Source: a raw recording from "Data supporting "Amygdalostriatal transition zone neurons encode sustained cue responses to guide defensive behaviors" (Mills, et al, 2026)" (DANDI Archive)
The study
The authors image calcium signals of Drd1a- or Drd2-expressing neurons of the amygdalostriatal transition zone (ASt), between the amygdala and the tail of the striatum, in freely moving mice. The mice do a Pavlovian task with a reward tone and a shock tone, or contextual fear conditioning; in controls, tones and outcomes are unpaired. The study asks how these neurons represent threat and reward cues and how this relates to defensive behaviour.

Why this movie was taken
It is one of many trials (imaged trial 3 of 22), not chosen for its content. Male Drd1a-Cre mouse 6860, unpaired control, control counterpart of the shock tone. One-photon head-mounted Miniscope; the calcium indicator (unnamed) brightens when a neuron is active. Left: fluorescence, mostly out-of-focus glow, fixed contrast. Right: local change from each pixel's baseline (30th percentile in the clip), smoothed over space and 3 frames, diffuse background subtracted; active cells are bright spots, paired light and dark edges are residual motion. 159 frames over 21.11 s, about 0.13 s apart, 2 raw frames averaged in each. Authors' motion correction; bleaching not corrected. Tone and behaviour times cannot be aligned with the imaging. Scale not recorded; view may be rotated or mirrored.

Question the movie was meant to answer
Does fluorescence of Drd1a-expressing ASt neurons change during a trial with a tone that does not predict an outcome, and if so where and when?

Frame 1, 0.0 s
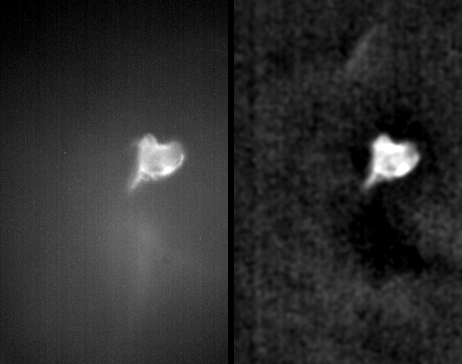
The amygdalostriatal transition zone holds mostly inhibitory, striatum-like projection neurons, and Drd1a-Cre confines the indicator to those expressing the D1 dopamine receptor. In other striatal regions such neurons sit at hyperpolarised potentials and fire sparsely, when convergent excitatory input, typically cortical or thalamic, drives them past threshold; dopamine acting on D1 receptors raises their excitability (PMC3585935). Spiking opens voltage-gated calcium channels, and the indicator reports the calcium rise, lagging and outlasting the spikes. Here the tone predicts no outcome, so the trial asks how these neurons behave without a learned association.

One cell-like body, the bright cell, starts above its own later baseline, but only by about 2–3 raw units on some 136, a few per cent of its fluorescence. That small excess need not be calcium; bleaching would also give a high start, so activity would need a distinct rise. The body is angular with a tapering extension, like a neuron with a proximal dendrite, yet its lobed outline is about twice as wide as typical active Drd1a cells in another mouse recorded in the same format. If the magnification is similar, a few touching cells or fluorescent debris is as likely. The rest of the population shows no comparable activity; the glow below is out-of-focus tissue, and the dark area around and below the bright cell may partly reflect background subtraction. Whether the tone has begun is unknown.

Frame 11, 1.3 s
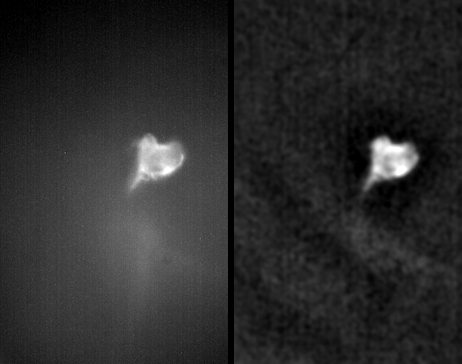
The bright cell loses a little of its small excess over the first second, with body and extension fading together and no new rise. Its brightness falls by about 1%, smoothly, as bleaching would; calcium held up by continued firing is possible, but nothing here requires it.

No second neuron joins it. Oblique bands below the cell appear at 0.1–0.3 s and are gone by 0.4 s, without a soma-like outline. In another Drd1a mouse recorded in the same format, active cells at most halve their signal in a similar time, so these bands are probably vessel edges or out-of-focus tissue shifting slightly as the mouse moves. The dark zone beneath the cell narrows and gives way within one frame, at 1.3 s, to a faint band, while the cell stays bright. Subtraction around the cell therefore cannot explain most of it; a shift in the out-of-focus glow, from movement or possibly deeper neuropil activity, fits better.

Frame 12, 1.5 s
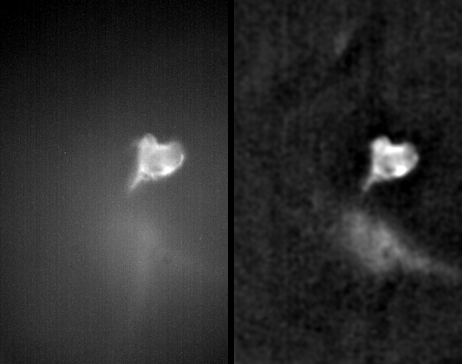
The out-of-focus tissue below the bright cell probably jumps to a new position or depth, although a second calcium source cannot be excluded. The faint band grows into a broad, blurred patch with a tapering arm, and in the unprocessed view the glow there steps up by about 7% within a single 0.13 s frame. At the same moment part of the surrounding field dims by about 2% and a small light-dark pair appears farther away, the sign of displaced tissue. A burst in an out-of-focus neuron, with calcium entering soma and dendrite, could rise this fast, as could synchronous input to several cells or their neuropil, but neither would darken tissue elsewhere.

The bright cell keeps its position and most of its signal, so whatever moves is not moving with it. The blurred patch is called the deeper source here, though it could equally lie nearer the lens. A plateau without decay would favour a held displacement; a peak followed by decay would favour calcium.

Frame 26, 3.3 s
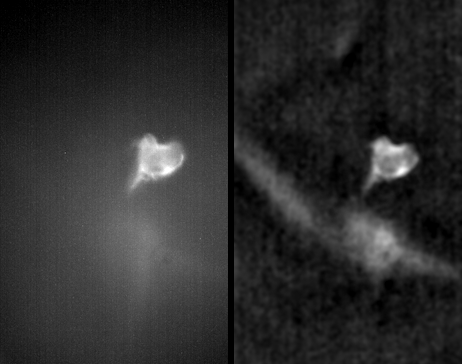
The deeper source holds an almost flat plateau for nearly two seconds, with its place and arm unchanged and its core slightly more distinct. A transient left by spikes would decay, and even sustained firing in several overlapping neurons would rarely stay this level after so abrupt a start. Tissue resting in a displaced position fits better: the structure on the bright cell's far side now lies about one-twentieth of the cell's width from where it began, and it stays there. A sideways slide of the glow alone is too small to make so bright a patch, so a change in depth or tilt is probably involved, and coincident activity remains possible.

The bright cell's body dims gradually, with no sharp drop and no new rise, while the cell itself does not move. Slow bleaching explains this without any change in firing, though slow calcium clearance would look alike.

A long oblique band on the other side of the patch fades in and out over fractions of a second, and is strongest at the end. The patch does not follow it, so the two probably have different causes. Such rapid reversals suit a shifting vessel edge or out-of-focus tissue better than slowly clearing somatic calcium, but brief neuropil activity is not excluded.

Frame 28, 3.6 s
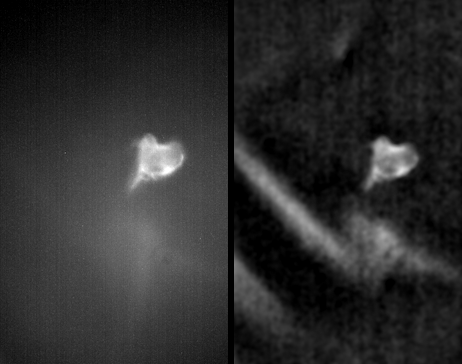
The tissue around a blood vessel is probably shifting or changing shape, rather than new neurons starting to fire. Within about 0.3 s the oblique band strengthens and reaches the deeper source, while a second, roughly parallel band emerges farther from the bright cell, leaving a dark lane between them. Blood absorbs light and vessels carry no indicator, so a vessel that narrows or moves in depth could brighten along both margins; a simple sideways shift would more likely brighten one and darken the other. Background subtraction may deepen the lane, and activity in neuropil alongside it remains possible.

The deeper source dims and its core blurs as the bands strengthen, so the earlier separation of their causes now looks less secure. Slower firing could contribute, but a shared optical change fits this quick, coordinated shift. The bright cell stays in place with its fluorescence only slightly lower, showing no new burst.

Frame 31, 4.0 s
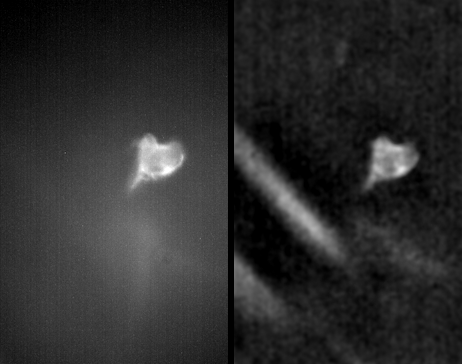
The deeper source below the bright cell is lost within about 0.4 s, after lasting more than two seconds. Its core goes first, then its arm thins to a faint trace. If this was calcium, the neurons would have had to stop firing together and clear about 70% of the signal in under 0.3 s; Drd1a cells in other mice of this study lose at most about half in that time. The small light-dark pair farther away, a sign of displaced tissue, fades over the same interval. Tissue settling toward another position or depth therefore explains the patch better than neuronal activity, though a burst ending by coincidence remains possible.

The oblique band does not fade with the patch. It stays bright, separates from it and shifts slightly toward the bright cell, while the second band persists, so a vessel or nearby out-of-focus tissue is probably still displaced or changing shape. The bright cell keeps its outline and fluorescence almost unchanged, with no new burst.

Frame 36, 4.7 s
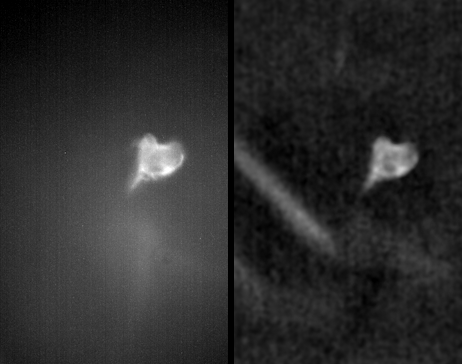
The vessel or out-of-focus tissue beside the bright cell is probably relaxing back toward its resting position or calibre. Both oblique bands fade together: the nearer one holds its strength until about 4.3 s, then dims steadily and narrows, while the farther one loses more than half its strength by 4.7 s. The dark lane between them lightens over the same period. The nearer band also slips slightly away from the bright cell, reversing its earlier shift. A shared return fits one vessel with two margins, moved by brain motion or changing diameter. Calcium clearing from neuropil could also fade this smoothly, but would not by itself explain the sideways slip. Some of the lane's lightening may come from background subtraction.

The bright cell stays in place and keeps most of its fluorescence, with no new burst. A small dim spot inside it becomes clearer, perhaps a nucleus with little indicator or a gap between touching cells. The deeper patch does not return, so the case for a second active neuron remains weak.

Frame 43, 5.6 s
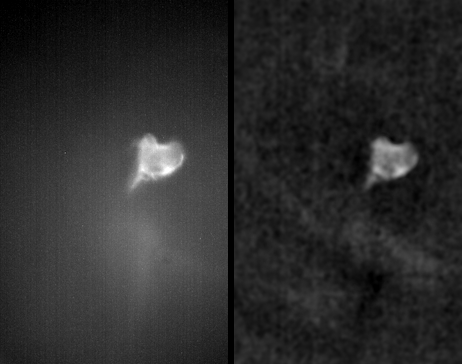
The vessel or out-of-focus tissue beside the bright cell has now snapped back, but not by the steady relaxation inferred at 4.7 s. The nearer band first strengthens again until about 5.2 s, then falls from clearly visible at 5.3 s to a bare trace at 5.6 s. It loses about three-quarters of its signal in under 0.3 s, faster than Drd1a cells elsewhere in this study lose calcium signal, so brain motion, perhaps as the mouse moves, is the likelier cause; a change in vessel calibre alone would probably be slower.

As the band collapses, a faint patch and arm are left below the bright cell, where the deeper source lay. They are scarcely stronger than before, so the band's loss does not bring the patch back; weak activity in deeper neurons remains possible.

The bright cell keeps most of its fluorescence, with no new burst. Thin dark margins now appear in its notch and beside its tapering extension, which looks shorter; a small optical change explains this better than local calcium loss in a dendrite.

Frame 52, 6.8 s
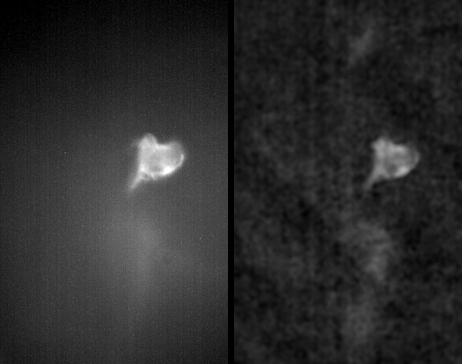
The brain probably shifts again under the lens between 6.4 and 6.7 s, after most of a second with little lasting change. The arm beside the faint deeper patch disappears and the dark wedge below it fills in. The patch condenses into an elongated spot along one edge of the deep glow, with a fainter one in line beyond it, while a short streak appears on the far side of the bright cell. Near-simultaneous changes at such separate sites fit displacement of out-of-focus tissue better than several neurons starting to fire together, though a weak deep calcium rise cannot be excluded.

The bright cell barely takes part: its position changes by less than a tenth of a pixel. It is therefore probably held differently from the moving tissue, perhaps against the lens face, or lies in a less mobile plane. The dark margins in its notch and beside its extension fade, and the extension looks long again, so its shortening was optical and not calcium loss in a dendrite. The cell's signal is slightly lower and its dim interior spot clearer, consistent with bleaching, slow calcium clearance or a small focus change; no new burst appears.

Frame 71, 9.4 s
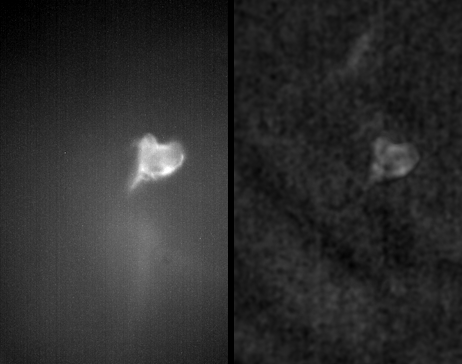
The bright cell's excess signal is running down without any new burst, falling clearly between 6.8 and 9.4 s. In the unprocessed view the cell remains very bright, so most of its fluorescence is a standing level and the decline is modest by comparison. Bleaching of a strongly labelled body explains this most simply; slow calcium clearance is possible.

Below it, the elongated spot and its fainter neighbour join into one band by about 8.0 s. The band holds until about 9.1 s, then disappears by 9.4 s as a dark oblique lane appears, in roughly the orientation of the earlier vessel-like bands. As it goes, the surrounding glow brightens briefly, by about 3%. Neurons falling silent together would rarely lose calcium so quickly, and would not brighten the field, so displacement of a vessel or out-of-focus tissue is likelier. The streak on the cell's far side persists, becoming longer and thinner, so the tissue is probably not simply returning to its earlier position. The tapering extension loses its excess signal but remains visible in the unprocessed view, so its process has not retracted.

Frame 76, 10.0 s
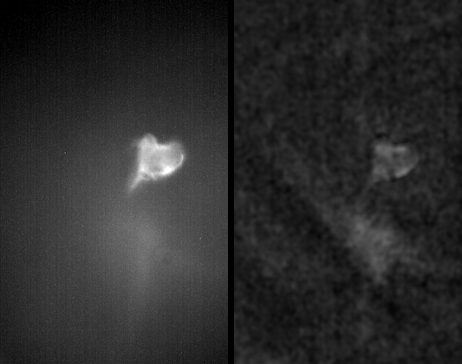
The tissue probably jumps between two positions or depths it has already visited. The dark lane below the bright cell first deepens and spreads at 9.5–9.6 s, much as in the clip's first second, and the streak on the cell's far side again lies where it did then. The lane fades by 9.9 s. About 0.1 s later a broad patch with an oblique arm fills the same place, resembling the source first seen at 1.5 s. A burst in deep neurons could brighten this fast, but it would not explain why the streak on the cell's far side is lost and the pale zone beyond the lane darkens at the same moment.

The bright cell supports an optical change: a dark margin returns in its notch and its edges sharpen unevenly, as at 5.6 s, with no overall rise to suggest new spiking. The deep glow changes little in the unprocessed view, while part of the surrounding field dims by about 2%. At 9.4 s the tissue had not simply returned to an earlier position, but that now holds only for that moment. Prompt loss of the patch would further weaken the calcium explanation.

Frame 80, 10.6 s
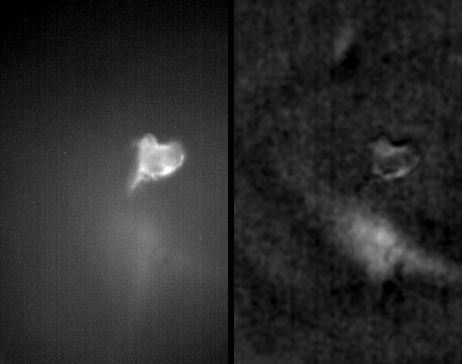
The deep source below the bright cell strengthens instead of vanishing, so the prompt loss that would have weakened the calcium explanation has not come. Between 10.0 and 10.4 s the patch brightens, gains a compact core and extends a broad arm away from the bright cell. It then levels off, with faint brightening in the unprocessed glow. Spikes loading calcium into a deep neuron and its dendrite, or into several overlapping cells, could do this.

The tissue is clearly moving too. A distant light-dark pair emerges at 10.2 s and strengthens alongside the patch, much as at 1.5 s. The same combination recurring favours a repeated shift in position or depth, and the three-frame smoothing could turn a sudden shift into this ramp. Movement could also accompany real firing, as in other striatal D1 neurons.

The bright cell shows no burst: its excess shrinks to uneven edges, while the dark trace along its extension fits displacement, since the process stays intact in the unprocessed view.

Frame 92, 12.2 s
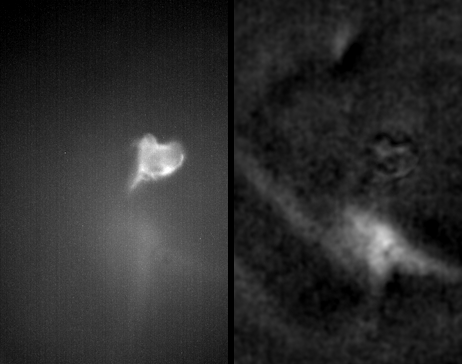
The deep source below the bright cell stays on for about two seconds, but in two flat steps rather than as a growing response. Its level is steady until 11.0 s, then core and glow rise within about 0.3 s, a second process lights up at an angle to the first arm, and both hold until about 12.0 s. The tail and arm follow faint features already present in the unprocessed glow, so a standing labelled structure is brightening. Sustained spiking in a deep neuron and its dendrites, or in overlapping cells, could do this. However, the structure on the bright cell's far side lies slightly farther from its starting place after the step, and the whole pattern matches that of 1.6–3.0 s, so the tissue has probably returned to the same displaced position and then gone a little beyond it.

At 12.2 s the oblique band and its fainter parallel begin to return with a dark lane between, as at 3.6 s, probably from vessel or tissue displacement. The tail shortens with them, while the core is still bright.

The bright cell shows no burst; its remaining excess fades to uneven traces.

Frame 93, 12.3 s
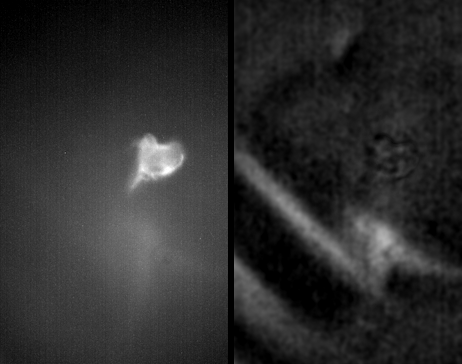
The tissue around the presumed vessel shifts abruptly again, and the deep source below the bright cell loses contrast in the same step. Within about 0.13 s, both oblique bands strengthen sharply and the lane between them darkens, while the patch dims, its arm thins and its flank beside the nearer band falls away. In the unprocessed view the patch itself has not yet lost light; its surroundings are beginning to brighten, so part of the dimming is relative to them. A blood-filled vessel moving or changing depth could do this, by absorbing light along its core and exposing brighter tissue along its margins; background subtraction may deepen the lane.

This repeats the sequence at 3.6–4.0 s, including the start of fading of the distant light-dark pair. A shared displacement probably drives both patch and bands. The core remains, so sustained deep activity is not excluded.

The bright cell stays in place with no burst, and its remaining uneven traces weaken.

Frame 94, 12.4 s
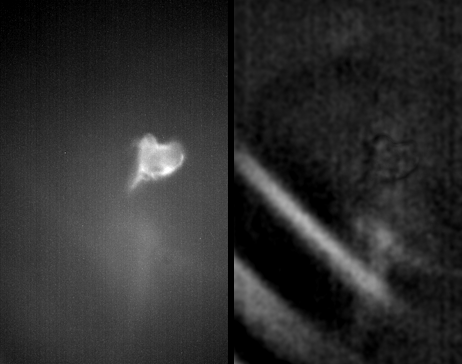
The whole field brightens abruptly as the deep source below the bright cell collapses in contrast, so an optical change and not a neuronal one probably dominates. Within about 0.13 s the glow far from the bright cell gains roughly 4%, the core falls from a compact patch to a smudge, its arm shrinks to a trace, and the distant light-dark pair disappears. Meanwhile the nearer band brightens, sharpens and extends past the patch, and the lane beyond it darkens. In the unprocessed view the patch still glows almost as before, so its loss is largely relative to brighter surroundings and its speed cannot by itself rule out calcium. The simultaneous change at so many sites can: a jump of the tissue to another position or depth, carrying a vessel with it, fits better than neurons falling silent. Some weak deep activity may persist in the remnant.

The bright cell fires no visible burst. Only thin dark traces remain along its edge and extension, while its standing fluorescence changes little and with the field, so a small optical change is likelier than calcium loss.

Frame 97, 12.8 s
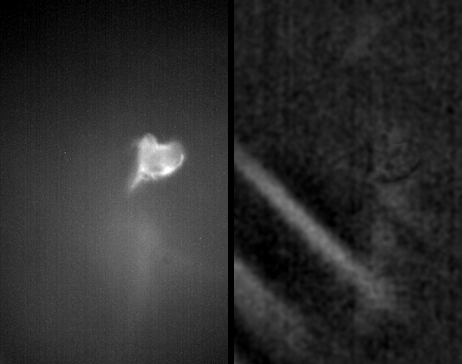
The vessel or out-of-focus tissue below the bright cell is probably relaxing from its sharpest displacement so far. The nearer band peaks at about 12.6 s, together with the field-wide brightening, then dims along its length, and most of its far end is lost by 12.8 s. The farther band fades with it, the dark lane between them lightens, as at 4.7 s, and the surrounding glow begins to fall back. Such a coordinated fade suits one vessel with two margins easing back in position or depth; clearance of calcium from neuropil on both sides is possible but would need to be quick and matched.

The deep source does not recover as the bands weaken. Its remnant sinks to a faint trace, and only now does its unprocessed glow clearly fall, so the weak persistent activity allowed at 12.4 s loses support. Patch and bands can therefore fade together.

The bright cell shows no new burst; only thin dark traces mark its margins.

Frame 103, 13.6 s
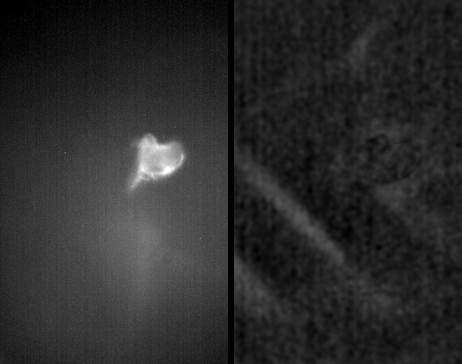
The vessel or out-of-focus tissue below the bright cell does not ease straight back, so the smooth relaxation inferred at 12.8 s was premature. The nearer band dips at 13.0 s, regains strength by 13.1 s and holds until about 13.4 s, then loses much of its signal by 13.6 s. The farther band and the dark lane between them weaken in the same step. This hold and fast collapse repeat the sequence at 5.0–5.6 s. Matched calcium clearance in neuropil on both sides would rarely be so abrupt, so brain motion moving one vessel remains likelier, though some band persists.

A faint streak on the bright cell's far side comes up by 13.1 s and changes from thin and straight to broader and curved by 13.6 s, probably also displaced tissue. The deep source does not return. The bright cell shows no burst: dark traces gather in its notch while its standing fluorescence is unchanged, which suggests another small shift.

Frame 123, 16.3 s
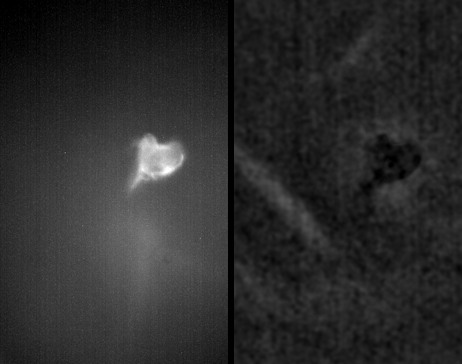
The bright cell's fluorescence has kept running down and now lies below its baseline. From about 14.5 s a deficit fills the body, and by 16.3 s it is deeper and includes the tapering extension. Its cell-shaped outline fits a real signal loss better than the earlier edge-like traces did, although the unprocessed cell has lost only about 3% since the start. A steadily falling trace would cross a 30th-percentile baseline about 70% through the clip, near 14.8 s, so this crossing need not mark sudden inhibition. Bleaching or slow calcium clearance remains likelier; the pale rim around the cell is probably partly subtraction.

The presumed vessel keeps being disturbed. Its bands nearly vanish at 13.8 s, return by 14.0 s, last until 14.7 s and are gone by 15.0 s. From 15.2 to 16.0 s they build again, but along the nearer band's far end, with a third parallel band below the cell. By 16.3 s that length has faded, the opposite length is bright instead, and its line lies slightly closer to the bright cell. Tissue tilting or changing depth fits this better than repeated neuropil firing.

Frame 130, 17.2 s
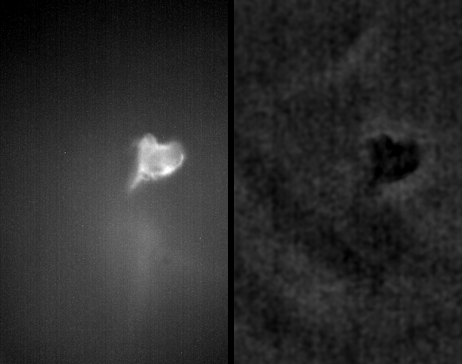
The presumed vessel or out-of-focus tissue below the bright cell shifts again, this time reversing its contrast. The nearer band holds its new length at 16.4 s, then is lost between 16.6 and 16.8 s. From 17.0 s a dark lane develops near the same line, with a diffuse pale zone beyond it, much as a lane appeared at 9.4 s. The surrounding glow falls by about 1–2% over the same half-second. Neuropil falling silent could dim the band, but a swing from above to below baseline along one line, with the field dimming as well, fits an absorbing vessel changing position or depth better.

The bright cell shows no burst, and its body falls further below baseline. The deficit in its tapering extension nearly vanishes at 16.6 s as the band weakens, then partly returns by 17.2 s. A slow decline alone would not restore the extension, so a small shift or focus change probably adds to it. The process remains visible in the unprocessed view, and no second neuron clearly activates.

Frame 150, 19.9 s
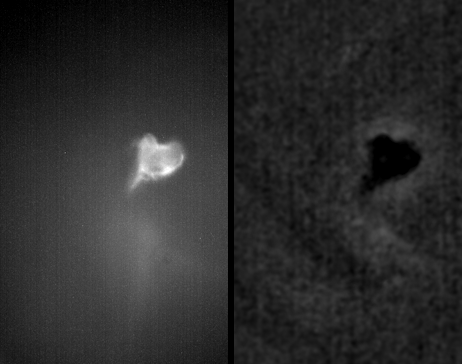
The tissue below the bright cell probably settles into a displaced position and then jumps out of it. The dark zone blurs at 17.6 s and lightens by 18.2 s, then deepens into a broad, forked lane by 19.0 s and holds through 19.5 s, while the streak on the cell's far side strengthens. By 19.9 s the lane is mostly gone, a pale oblique patch lies where part of it was, and the streak has nearly vanished. This repeats the exchange at 9.4–10.0 s. Deep neurons pausing and then firing could darken and brighten that region, but would not explain the distant streak's matching loss, so movement of a vessel or out-of-focus tissue remains likelier.

The bright cell shows no burst. Its deficit eases slightly around 18.6–19.5 s, when the surrounding glow also brightens by about 1%, and deepens again at 19.9 s as that glow falls. Its new uniformity is partly the floor of the display, which most of the body has now reached. Bleaching or calcium clearance probably supplies the downward trend, with small optical changes superimposed; the unprocessed cell barely changes, so sudden inhibition is not needed.

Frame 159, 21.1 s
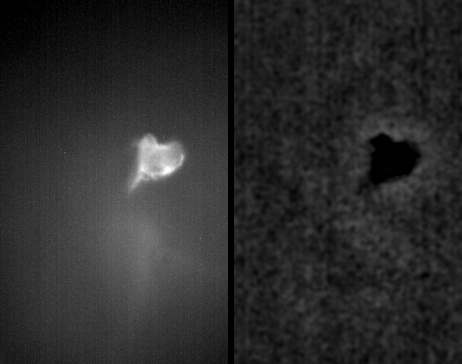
The vessel or out-of-focus tissue below the bright cell probably shifts once more, without any clear sign of a new neuron firing. Both oblique bands emerge at 20.7 s, brighten with a dark lane between them by 20.8 s, and are gone by 21.1 s. Paired margins coming and going this fast again suit displacement better than matched calcium clearance in neuropil, although the last frame is noisier and could hide a weak remnant. The pale patch and arm nearer the cell persist while the bands rise, then blur, so patch and bands do not simply replace each other. Weak deep activity there remains possible.

The bright cell's body stays below baseline throughout, at the floor of the display, while the deficit in its extension weakens by 21.1 s, probably through noise or a small focus change, since the unprocessed cell looks the same. Across the clip, this cell loses about 4% of its brightness in a smooth, slowing decline, probably bleaching or slow calcium clearance, and never rises distinctly; active Drd1a cells in another mouse rise by several raw units within half a second. With tone timing unknown, this one trial gives no convincing evidence of a tone-evoked response, but cannot exclude a weak or deep one.

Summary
Drd1a-expressing ASt neurons are probably inhibitory, striatum-like projection cells; elsewhere in the striatum such neurons stay quiet until convergent excitatory input drives spikes, whose calcium the indicator reports. Here one bright, angular structure, possibly a neuron with a proximal dendrite, begins above its baseline (0.0 s), runs down smoothly with no distinct rise, and lies below baseline from about 14.6 s to the end. It loses only about 4% of its brightness, so bleaching is likelier than a response, though slow calcium clearance is possible. It stays within a tenth of a pixel while tissue around it shifts by two to three pixels.

A blurred, out-of-focus source below it brightens at 1.5–3.6 s and 10.0–12.2 s. It rises in abrupt steps, holds flat plateaus without decay, and loses contrast within about 0.4 s, twice as oblique bands appear. Those bands strengthen and fade repeatedly (about 0.1–0.3, 3.3–5.5, 12.2–14.7, 15.2–16.6 and 20.7–21.0 s). Distant features shift in step, the whole field brightens or dims by a few per cent (9.4 and 12.4–12.8 s), and the same spatial patterns recur. Displacement of a vessel or out-of-focus tissue explains this better than neurons starting and stopping together, but weak deep activity is not excluded.

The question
The movie answers this only partly. Fluorescence does change: the bright cell declines throughout (compare 0.0, 10.0 and 21.1 s), the region below it brightens twice (1.5 and 10.0 s), and oblique bands come and go (4.0 and 12.8 s). None of these is a convincing neuronal response. The decline looks like bleaching, and the other changes are mostly better explained by displacement: patch and bands can lose 70% or more of their signal in under 0.3 s, whereas the active Drd1a cells measured in two other mice lost at most about half. No other in-focus neuron clearly activates. Because tone timing is unknown, no change can be tied to the tone, and a weak or deep response could be missed. One unpaired trial cannot show how these neurons generally respond.

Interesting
1. The bright cell has intense standing fluorescence, is about twice as wide as typical active Drd1a cells in another mouse recorded in the same format, and only fades (0.0–21.1 s). It may be a silent but strongly labelled neuron, a clump of unhealthy cells, or autofluorescent material held against the implanted lens, which would explain why it does not move with the tissue. If the light is switched on for each trial, bleaching would start afresh each time. Confidence that it is not dynamically active here: high; in what it is: low. Test: look for transients and repeated declines across the 22 trials, compare calcium-independent excitation, and check histology.

2. Different lengths of the oblique bands light up, and their line slides by several pixels (4.1–4.7 and 14.6–16.6 s). A vessel edge may be moving in position or depth. Implanted gradient-index lenses have strong astigmatism (PMC10838304), so, if one was used, a stretched image of an out-of-focus source is an alternative. Confidence in displacement: moderate; in a vessel: low. Test: label plasma with an intravenous dye and record head acceleration.

3. The out-of-focus source twice lasts about two seconds, with nearly the same spatial pattern and the same small shift of distant tissue each time. A sideways slide of the glow alone is too small to produce it, so a change in depth or tilt is needed, or firing that accompanies movement and ends with it. Confidence in displacement: moderate. Test: image a calcium-insensitive fluorophore alongside the indicator, at several depths, with synchronised behaviour.

